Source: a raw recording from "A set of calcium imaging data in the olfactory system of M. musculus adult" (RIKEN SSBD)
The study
In vivo two-photon GCaMP imaging of the adult mouse olfactory system, from sensory neurons and their axon terminals to mitral/tufted cells, comparing activity during nasal airflow and during odors at several dilutions.

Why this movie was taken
It is one of many odor trials, not chosen for what it shows, and may be uneventful. A living, tracheotomized mouse, GCaMP3 in mitral/tufted cells (dendrites in glomeruli, inferred), is exposed for 12 s to octylamine 1:100 (inferred from the file label). Artificial sniffing is one cycle per 0.6 s (inferred). Stimulus times are not recorded; onset at about 55 s is inferred, so the end would be near 67 s. Both panels show the same 429 x 24 µm strip, 0.66 µm per pixel. Top: fluorescence, gray, lightly smoothed. Bottom: dF/F against the mean of 48-53 s, 4 µm blur: black no change, red +30%, yellow +80%, white +150% or more, blue -25%, cyan -50%. Detector offset is not subtracted. 264 frames, 0.106 s apart, each the mean of 3 scans, cover 48.0-75.8 s of an 81 s recording. Motion and bleaching are uncorrected, so shifts or drift can mimic signal. No structures are labelled.

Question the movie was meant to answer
Does fluorescence in this strip change around the odor exposure, and if so where, when and in which direction?

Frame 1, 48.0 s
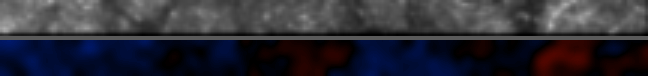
The tissue is probably the glomerular layer of the olfactory bulb, where sensory axons carrying one odorant receptor type converge on a glomerulus and release glutamate onto the apical dendrites of mitral and tufted cells. Those dendrites depolarize, calcium enters through voltage-gated channels and NMDA receptors, and GCaMP3 brightens; periglomerular and short-axon cells supply inhibition that can hold activity down. The strip crosses several patches of granular, bright neuropil, each tens of micrometres wide and parted by darker gaps, which fits a row of dendritic tufts separated by cell-poor-in-GCaMP juxtaglomerular territory. The patch near one end contains bright, thread-like processes, probably dendrites.

Octylamine, an amine, should recruit only glomeruli whose receptors bind it, so the trial asks which tufts are excited, suppressed or left alone. Because the mouse is tracheotomized, artificial sniffing sets nasal airflow, which in other work can itself drive sensory neurons mechanically.

The dendrites are now in their pre-odor state, about 7 s before the inferred onset. Calcium signal sits slightly below the baseline mean in most tufts and modestly above it in a central one and in the thread-rich one. This unevenness may reflect spontaneous or sniff-linked activity, but noise or slight tissue movement could produce it too.

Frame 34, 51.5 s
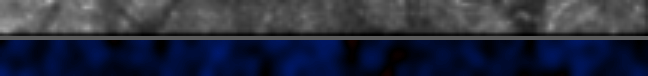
Mitral/tufted dendrites are in their pre-odor state, and their calcium follows the artificial sniff rather than drifting at random. Nearly every tuft rises and falls once per 0.60 s. The swing is largest at the end opposite the thread-rich tuft and in the central tuft (about 6-7% either side of the mean), about 4% in the thread-rich tuft and only 2% in the tuft across the gap from it. Airflow probably drives sensory neurons mechanically in each cycle. In other work airflow alone excites about half of all glomeruli, to differing degrees (PMC13116878), which fits this unevenness.

The central tuft crests about 0.1 s before the far end. Different crest times are expected if glomeruli receive airflow-driven input at different phases, and are hard to produce by moving the whole tissue. The neuropil also hardly shifts sideways within a cycle, although small movement in depth cannot be excluded.

At 51.5 s nearly all tufts sit about 4-6% below their 48-53 s mean because this moment falls in the trough of the shared rhythm. The dip does not mean inhibition.

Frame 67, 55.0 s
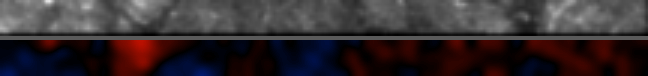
Mitral/tufted dendrites keep cycling with the sniff, and in one small tuft, set between two dark gaps toward the end opposite the thread-rich tuft, the successive crests grow. The crests average about 3% above baseline at 53.7 s, 5% at 54.3 s and 16% at 54.8 s, with the tuft's core near 25%. By 55.0 s the tuft has slipped to about 11%, still standing out from its neighbours. The thread-rich tuft's crests grow only slightly, to about 11%, and the central tuft reaches about 10% once, so no tuft has yet responded strongly.

Crests that grow over two or three cycles would fit sensory axons releasing more glutamate onto this tuft with each airflow cycle, but they come before the inferred odor onset. A comparable early rise appears in only one of three repeat trials of the same field. Spontaneous or variable airflow-driven activity is therefore likelier than the odor. The tuft's fine processes do not shift sideways as it brightens, which makes movement within the plane an unlikely cause.

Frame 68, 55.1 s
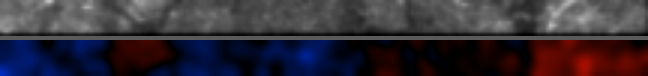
Mitral/tufted dendrites of the thread-rich tuft begin to depart from the sniff rhythm: their calcium rises from about 4% to 11% above baseline, up to nearly 20% in places, while almost every other tuft is falling. The far end drops to about 7% below baseline and the central tuft to about 6% below, which is the ordinary trough of the cycle. A rise against the shared trend, across the tuft's width, suggests fresh sensory input to this glomerulus. It is no larger than the tuft's own crest at 54.8 s, however, so an odor response is not yet established.

The small tuft falls with the others, from about 11% to 4%. It has been declining since its crest 0.3 s ago, and the swing is within what the dendrites show in every cycle, so the decline needs neither tissue movement nor an unusually fast loss of calcium from GCaMP3. Its earlier crest was a brief enlargement of the sniff-linked signal, not a lasting rise.

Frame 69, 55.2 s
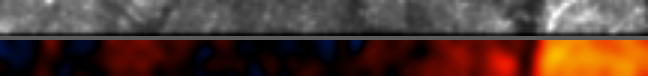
Mitral/tufted dendrites of the thread-rich tuft are now being strongly excited. Their calcium signal jumps from about 11% to about 55% above baseline in one 0.1 s step, across the tuft's full visible width. Threads and the granular neuropil between them brighten together without moving, and the rise stops sharply at the dark gap bordering the tuft. A focal shift is therefore unlikely as the main cause, and the step is about five times the tuft's usual airflow-driven swing.

The sister dendrites of one glomerulus are probably receiving a synchronized burst of glutamate from sensory axons, with spillover and electrical coupling helping them act together. The timing fits octylamine being drawn in near 55 s, but a single spontaneous burst is not excluded until later sniffs are seen.

Across the gap, the neighbouring tuft climbs to about 30% near its border and averages about 17%, fading farther away. This could be weaker or slightly later recruitment of a second glomerulus, or scattered light. More distant tufts change little.

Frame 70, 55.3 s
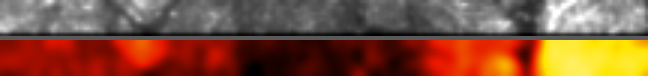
Excitation is spreading to more glomeruli while the thread-rich tuft keeps loading calcium: its mitral/tufted dendrites climb from about 55% to roughly 80-105% above baseline. Glutamate release from its sensory axons is probably continuing, though GCaMP3's slow binding could also stretch a brief burst.

In the tuft across the gap, calcium reaches about 40-60% near the border and rises through its whole width, averaging nearly 40%. The intervening gap rises less, to about 15%, so scattered light, which I had left open, is now less likely than real recruitment of this tuft, about one 0.1 s step behind the first.

Toward the opposite end, dendrites go from near baseline to about 20%, and the core of the small tuft between two gaps to about 40%. Weaker or later receptor input could explain the lag. This is about three times the far end's usual sniff-linked crest, and its neuropil does not shift sideways as it rises. Central tufts barely change, arguing against uniform brightening. Airflow has been cycling all along and moved these tufts by only a few percent, so airflow alone is unlikely to explain the surge.

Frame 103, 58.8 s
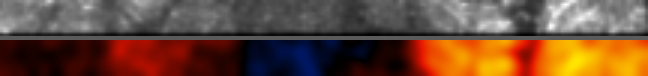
The mitral/tufted dendrites of two adjacent glomeruli hold a sustained response that is paced by the sniff. The thread-rich tuft peaks near 55.9 s at about 125% above baseline; its crests then fall to about 95% and its troughs to 53% by 58.7 s. Its neighbour across the gap reaches about 70% by 55.5 s and then cycles between roughly 50% and 80% with little decline. Calcium swings every 0.60 s in both, several times more widely than before the odor, while remaining high between crests. A single burst is thus excluded, and octylamine delivered with each inhalation, renewing glutamate release, fits best. The sag in the thread-rich tuft probably reflects sensory neuron adaptation, which other work places mainly in the nose (PMC4585128).

The central tuft does the opposite: it averages about 6% below baseline, up to 14% below at its focus in troughs, and its sniff-linked swing shrinks to less than half. Its airflow-driven input is probably being reduced. In other work, suppression of these dendrites is nearly always matched by reduced glutamate input (PMC8059884), so presynaptic inhibition or odor suppression of the sensory neurons are both possible.

At the opposite end, the dendrites swing between about 6% and 36% with each sniff, weakening by 58.8 s, while the small tuft holds about 15-30%.

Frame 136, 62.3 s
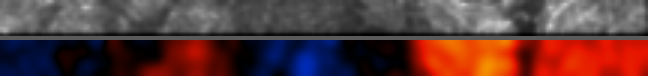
Mitral/tufted dendrites of the two excited glomeruli are diverging, although the odor is inferred to last until about 67 s. The thread-rich tuft decays smoothly under its sniff rhythm: crests fall from about 75% above baseline to 55%, and troughs from about 50% to 30%. The neighbour sags more gently, with crests near 65-70% and troughs falling from about 50% to 44%, so it is now the stronger responder. Each inhalation still adds a clear pulse of calcium in both, so sensory input continues but brings less lasting calcium. Receptor adaptation or presynaptic inhibition could act more strongly in one glomerulus.

Central dendrites stay about 7% below baseline, near 15% below at their focus, still with a reduced sniff swing, so their suppression is steady. Dendrites at the opposite end lose their odor-period elevation, cycling around baseline by 61-62 s as they did before the odor.

The small tuft stays about 16-28% up until 61.2 s, then fades to about 5% by 62.3 s. The tuft beside it has climbed to about 15% and now rises when its neighbours fall. This reversed phase points to input or inhibition with different timing, and tissue movement shared with its neighbours would not easily produce it.

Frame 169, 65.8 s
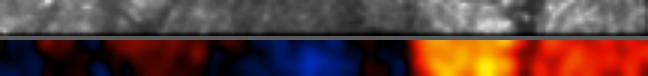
Mitral/tufted dendrites of the glomerulus across the gap have settled into a sniff-paced plateau, while those of the thread-rich glomerulus decline slowly. The neighbour swings between about 40% and 70% above baseline every 0.60 s, averaging near 55%, with at most a slight rise by 65.8 s. The thread-rich tuft swings between about 25% and 55%, its average easing from about 44% to 37%. Steady pulses in both mean that inhaled octylamine still releases glutamate in each cycle. The thread-rich glomerulus has adapted more, whereas in its neighbour adaptation and input now nearly balance.

Central dendrites stay about 8% down, 10-15% down at their focus, without deepening, which fits steady suppression better than progressive bleaching.

The small tuft wavers between about 5% and 20% and weakens after 64.6 s, so any drive there is faint. The tuft beside it averages about 10% and keeps swinging out of step with its neighbours, while the far end simply follows the sniff around its baseline.

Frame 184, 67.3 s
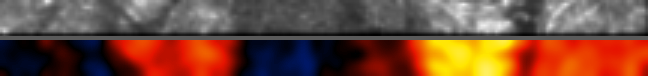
Mitral/tufted dendrites in the tuft beside the small one are abruptly recruited near the inferred odor end. Their calcium cycles around 0-14% above baseline until 67.0 s, then rises over three successive 0.1 s steps to about 33%, near 45% in the core. The small tuft joins a step later, reaching about 26%, while the far end stays near baseline. The start lies about 12 s after the first strong response, the length of the exposure, so an odor-offset response is likely. Three repeat trials of the same field show the same surge in the tuft beside the small one, likewise about 12 s after their onset, which makes movement an unlikely cause. Release from odor-driven inhibition or a late burst of sensory input could produce it. Offset responses are known but uncommon in mouse glomeruli, about 2% of responding regions in one study (PMC3578271).

The glomerulus across the gap keeps pulsing with each 0.60 s sniff, between about 45-55% and 70-80%, its crests and troughs slightly higher than before. The thread-rich tuft pulses between about 22% and 50%, ending near 38%. Central dendrites remain about 5-8% down.

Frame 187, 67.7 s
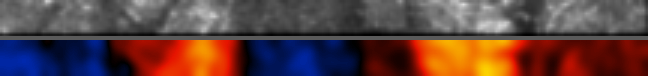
Mitral/tufted dendrites of the thread-rich glomerulus are losing calcium just after the inferred odor end, from about 38% above baseline to 13% by 67.7 s. The fall spans the tuft while its threads stay in place, and it already goes below the 22-25% troughs of recent sniffs, so waning glutamate input is likelier than an ordinary trough. The glomerulus across the gap falls from about 80% to 57%, which is no deeper than its usual trough, so it need not be ending its response.

The tuft beside the small one keeps rising, to about 43% with a focus near 60%, while the small tuft sinks from about 26% to 16%. Their joint recruitment has separated, and lasting excitation is supported only in the former. It rises as most other tufts fall, in keeping with its reversed sniff phase.

Central dendrites dip to about 10% below baseline and the far end falls similarly; both are in the trough of the shared sniff cycle, so this is not new inhibition.

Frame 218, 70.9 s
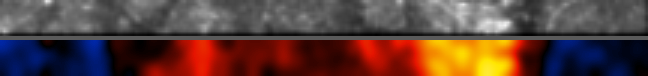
Mitral/tufted dendrites of the thread-rich glomerulus have ended their response, while those of its neighbour stay loaded but lose the sniff. The thread-rich tuft reaches baseline by 68.2 s and drifts to about 5-10% below it by 70.0 s; lost receptor input with lingering inhibition could cause this shallow undershoot. The neighbour still pulses between about 52% and 76% near 68 s, but from 69 s its swing almost vanishes and its calcium lies flat near 60%, then creeps to about 68%. Its excitation is therefore no longer delivered inhalation by inhalation. Tonic glutamate release or self-sustaining dendritic and tufted-cell activity fits better than fresh odor pulses. Prolonged glutamate signals after odor offset are known in other work (PMC8059884).

Central dendrites do the reverse: they climb from about 10% below baseline to a cycle averaging slightly above it by 70-71 s, and their sniff-linked swing returns to its pre-odor size. Release of suppressed airflow-driven input fits, and the still-loaded neighbour cannot alone have held them down. The patch beside the neighbour rises gradually from about 6% to 22%.

The small tuft fades to about 5% by 68.6 s. The tuft beside it peaks near 50% at 68.4 s and decays slowly, to about 23-30%.

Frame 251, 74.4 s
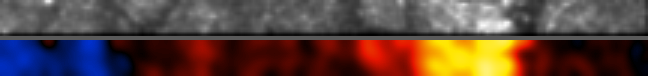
Mitral/tufted dendrites of the glomerulus across the gap are still gaining calcium, about 7 s after the inferred odor end, and a second patch is joining them. The glomerulus climbs gradually from about 68% to 82% above baseline with only weak sniff-linked swings. Clearing octylamine should produce a decline in sensory drive, so persistent dendritic excitation or tonic input is likelier than odor pulses. The adjoining patch grows from about 15-20% to 25-40%, a several-fold rise while the glomerulus gains only about a fifth, so glow from its neighbour cannot explain it. Both gains recur after the odor in three repeat trials of this field, which argues against accidental focal drift.

The thread-rich glomerulus recovers from its undershoot, from about 8% below baseline to about 4% above it by 74.4 s. That reversal argues against bleaching and fits transient inhibition or lost tonic input wearing off.

Central dendrites keep their full sniff rhythm, swinging between about 3% below and 12% above baseline, so their suppression has not returned. The far end cycles between about 2% and 15% below baseline. The tuft beside the small one fades from about 25% to about 10%, still out of phase with the others.

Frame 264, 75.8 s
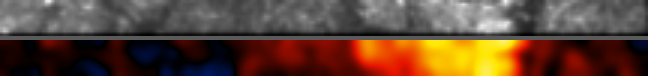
Mitral/tufted dendrites of the glomerulus across the gap end the recording still strongly loaded with calcium, about 75-90% above baseline almost 9 s after the inferred odor end. The patch beside it holds about 25-40%, with a focus near 55% at 75.8 s, so shared or spreading excitation is possible. Whether persistent firing or continuing tonic input maintains these signals cannot be resolved here.

The far end swings between about 15% below baseline and just above it every 0.60 s, while the tuft beside the small one swings in the opposite phase. These are the sniff cycles seen since before the odor. Airflow-driven activity arriving at different phases explains opposite swings better than tissue movement, because the neuropil barely shifts sideways within a cycle. The late signal in the active glomerulus carries little of this rhythm.

Central dendrites also follow the sniff, between about 4% below and 13% above baseline. They average about 6% above it, so their recovery from suppression has lasted. The thread-rich glomerulus sits slightly above baseline, at about 0-9%.

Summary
In what is probably the olfactory bulb's glomerular layer, sensory axons excite mitral/tufted dendrites, whose calcium GCaMP3 reports, while local interneurons can restrain them. Before 55 s most tufts cycled weakly (about 2-7% either side of the mean) with the 0.60 s artificial sniff. At 55.1-55.3 s the thread-rich glomerulus loaded calcium to about 90% above baseline, and its neighbour across a dark gap followed about 0.1 s later. Both then pulsed with every sniff. The thread-rich glomerulus peaked near 125% at 55.9 s, decayed smoothly to a plateau averaging about 40%, fell to baseline between 67.4 and 68.2 s, dipped 5-10% below it and recovered by about 73-74 s. This course fits adapting, odor-driven input. The neighbour held about 55-65%, lost its sniff rhythm from about 69 s, yet rose to about 80% by the end. Central dendrites averaged 6-8% below baseline from about 56 s to 67.7 s, with a weakened sniff rhythm, then regained both. The tuft beside the small one surged from 67.1 s to about 50% and decayed over several seconds, an apparent odor-offset response. A patch beside the neighbour rose only after the odor.

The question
Yes: fluorescence changes around the inferred exposure, in both directions. Frames from 55.1 to 55.9 s show the thread-rich glomerulus and its neighbour brightening, and 58.8 and 62.3 s show both elevated while central dendrites are reduced. Near 67.1-68.2 s one tuft brightens, the thread-rich glomerulus dims and central dendrites begin to recover, about 12 s after onset, matching the exposure. The neighbour stays high through 75.8 s. The same pattern, place by place, appears in three repeat trials of this field, so spontaneous activity and accidental movement are unlikely to cause the main changes. Across the four trials the onset also keeps a nearly fixed phase of the sniff, as expected if odor enters on an inhalation. Airflow was already cycling before 55 s and moved calcium only slightly, so airflow alone is an unlikely cause. Octylamine is the likeliest one, but without recorded stimulus times or a blank-odor trial, other effects of switching the stimulus are not excluded. In-plane movement was well below a micrometre; movement in depth was not measurable.

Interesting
1. The neighbour glomerulus switched from sniff-paced pulses to a high, nearly rhythmless signal after the odor. This is seen in all four trials. Persistent dendritic excitation or tonic glutamate release could explain it; prolonged and tonic glutamate signals occur in other glomeruli (PMC8059884). I am confident of the switch and unsure of the cause. Imaging the sensory terminals or glutamate on these dendrites would separate input from local persistence.

2. Central dendrites lost both mean calcium and more than half of their airflow rhythm during the odor, and regained both afterwards although the neighbour stayed active. The change is shallow but recurs in every trial, more weakly in the repeats. Reduced sensory input, through presynaptic inhibition or odor suppression of the sensory neurons, fits a report that suppressed dendrites usually receive less glutamate (PMC8059884). Imaging their sensory axons, or blocking GABA-B receptors locally, would test it.

3. The tuft beside the small one responded strongly only as the odor ended, and from within the odor period its sniff pulses ran opposite in phase to its neighbours'. The small tuft rose with it briefly. Release from inhibition is possible. Confidence in an offset response is high for timing, moderate for mechanism. Varying odor duration should shift it with odor end.

